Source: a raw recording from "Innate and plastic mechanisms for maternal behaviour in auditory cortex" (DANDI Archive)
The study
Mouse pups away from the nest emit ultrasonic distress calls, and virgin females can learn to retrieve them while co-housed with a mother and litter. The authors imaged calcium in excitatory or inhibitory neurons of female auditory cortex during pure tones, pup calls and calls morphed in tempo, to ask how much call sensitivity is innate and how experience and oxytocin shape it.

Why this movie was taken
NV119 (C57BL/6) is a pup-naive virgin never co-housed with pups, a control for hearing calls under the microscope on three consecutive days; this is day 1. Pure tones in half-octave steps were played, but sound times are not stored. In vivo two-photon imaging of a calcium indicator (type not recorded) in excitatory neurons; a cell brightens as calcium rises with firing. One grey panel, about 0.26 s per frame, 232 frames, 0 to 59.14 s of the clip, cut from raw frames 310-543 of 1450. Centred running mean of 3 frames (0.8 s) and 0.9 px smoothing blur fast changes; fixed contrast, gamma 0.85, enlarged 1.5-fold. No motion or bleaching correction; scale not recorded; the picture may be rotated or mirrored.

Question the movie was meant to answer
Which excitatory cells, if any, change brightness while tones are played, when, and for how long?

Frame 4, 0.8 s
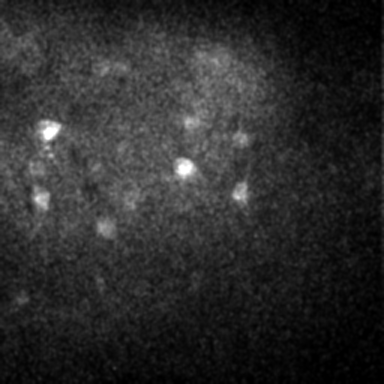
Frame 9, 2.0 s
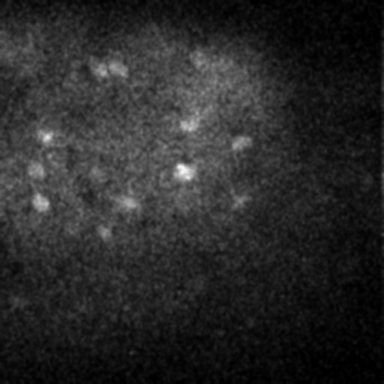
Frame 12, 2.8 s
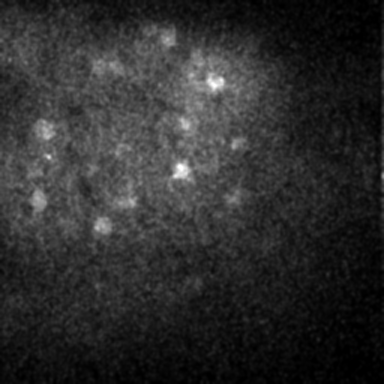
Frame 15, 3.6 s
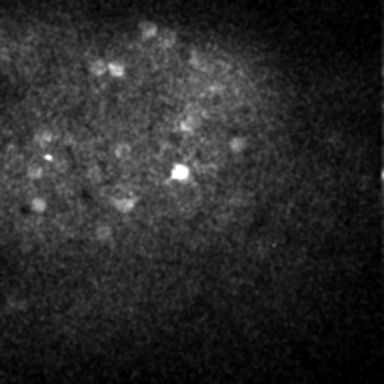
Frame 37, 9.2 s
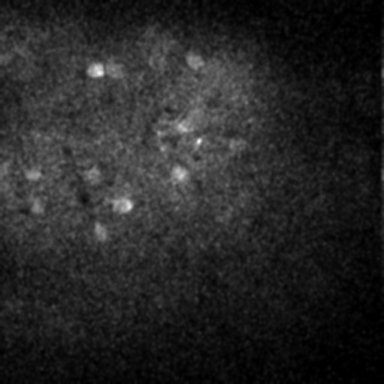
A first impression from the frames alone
Both large movements expose the same hidden layer of cells, giving depth-matched comparisons that revise two earlier judgements. Seen: at 0.8 s and 15.6 s the same out-of-plane somata appear in the same arrangement (the soma above the left edge cell, the soma below the right-edge cell, the soma below the central group). The tissue therefore seems to make a repeatable excursion rather than a random slip. Inference: the two visits can be compared at similar depth. The soma brightest at 0.0 s is still strong at 0.8 s but almost lost at 15.6 s, so its fall is probably a real loss of calcium and not only focus. The central soma with a thin process at 16.1 s has no clear counterpart at 0.8-2.0 s, so my note 10 may have been too quick to explain it by refocusing. The soma above the left edge cell is bright on both visits, so it may hold high indicator or calcium out of plane rather than having faded.

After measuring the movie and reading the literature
Brain movement briefly shows the same cells twice
Twice within 16 seconds the mouse's brain tissue shifted and the same three nerve cell bodies brightened in the picture, but the two shifts were not shown to be equally deep, so claims about cell activity rest on frames taken after the tissue settled.

No depth stack or unaveraged data exist here, so equal depth on the two visits, which the first reader's comparison needs, cannot be tested directly; indirect tests did not show it.

What is seen is firm. The tissue jumps twice, near 1 s and near 16 s, and three of three named cell bodies brighten at the same places both times. A blind search of 1178 sites found three clusters that brighten in both jumps, and these are the three named cells; only one isolated site lay elsewhere, and quiet controls gave 0, 0 and 4 sites. A steady cell loses about 63% of its signal both times, and an in-plane shift does not restore the image. The simplest inference is movement partly along the microscope axis, in a similar direction.

Only one of the three cells is strictly hidden. The soma below the right-edge cell appears in both jumps and a small third shift and never at rest. The soma below the centre also fires at rest, and the upper-left soma is already bright before the second jump, so those two are active cells as well and not simply a hidden layer.

The depth match is poor. Two neighbouring cells dim more in the second jump, texture agreement is 0.34-0.41 against about 0.58 for quiet frames, and the same in-plane shift can come with different focus. In another recording of the same field, two excursions bring back one of the three somata.

The two revised judgements partly survive when tested after the second jump. The brightest cell stays low after the steady cell has recovered, so its signal really fell, although defocus probably sharpened the drop. The central cell has a second strong rise at about 18.4-19.2 s. Its onset coincides with the small third shift, which counts against it; but at the same shift and the same steady-cell brightness it goes from 582 to 1493, so it is very likely real activity. Its first peak remains ambiguous.

The three-frame averaging smears movement and the display clips the brightest cells, so peak sizes are approximate, but neither could place cells repeatedly at three sites. The 59 s excerpt limits the count to two large excursions.

The nearest paper opened, PMC7318612, already describes axial movement that dims some structures and brightens others in two running bouts. The source paper could not be opened; its record says the videos are unaligned. What remains is a quality-control example: an unaligned analysis could mistake the soma below the right edge for a responding cell. No claim is made about tone responses, other mice or the cause of the movements.

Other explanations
1. Pure in-plane slip: about 3%. Rigid shifts do not restore the image, and new somata appear as a steady cell dims.
2. Calcium transients alone explain all three appearances: about 12%. For: upper left and LC demonstrably fire at other times, and LR and LC are absent in the second movie's excursions. Against: LR follows displacement (0.86), including a small third shift (538-593), and is never seen at rest; the steady cell dims.
3. Same depth on both visits, so peak brightness can be compared directly: about 10%. Against: unequal neighbours, texture, no close frame pair. For: the steady cell dims equally (365-374 v 368-437).
4. Display or averaging artefact creating the pattern: about 1%. The 3-frame mean smears motion and the display clips bright cells, but it cannot place somata repeatedly at three sites.

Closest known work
PMC7318612 (Ryan et al. 2020; opened, passages read). Same: in awake mouse cortex, axial movement changes brightness as structures enter or leave focus; the text on its Fig. 2E reports two running bouts that both decrease one structure and increase another. Differs: synaptic boutons in visual cortex with running speed and a reference volume; here somata in auditory cortex without stack, scale or behaviour. It notes somata usually change relatively little for a few micrometres. Left as new: only the example, in an unaligned public recording.
PMC5559509 (abstract only, not opened): motion correction for two-photon imaging in 2D or 3D; tissue shifts confound calcium signals; a method.
PMC7677212 (source): could not be opened.

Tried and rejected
Whole-image correlation between excursions (0.49-0.72 for all pairs) is dominated by bright cells and could not rank depth. Cell-masked texture is noise-limited (ceiling about 0.58). Matching frames on shift, the steady cell and a neighbour found no close pair (best cost 2.2). Peak-matching of bright spots gave 3 of 5 between excursions, but also 2 of 5 with frames before and after excursion 2, so it is not specific alone; the grid test replaced it. rec_15980721 as a surrogate stack failed: its steady cell barely dims. Other searches gave no closer paper.

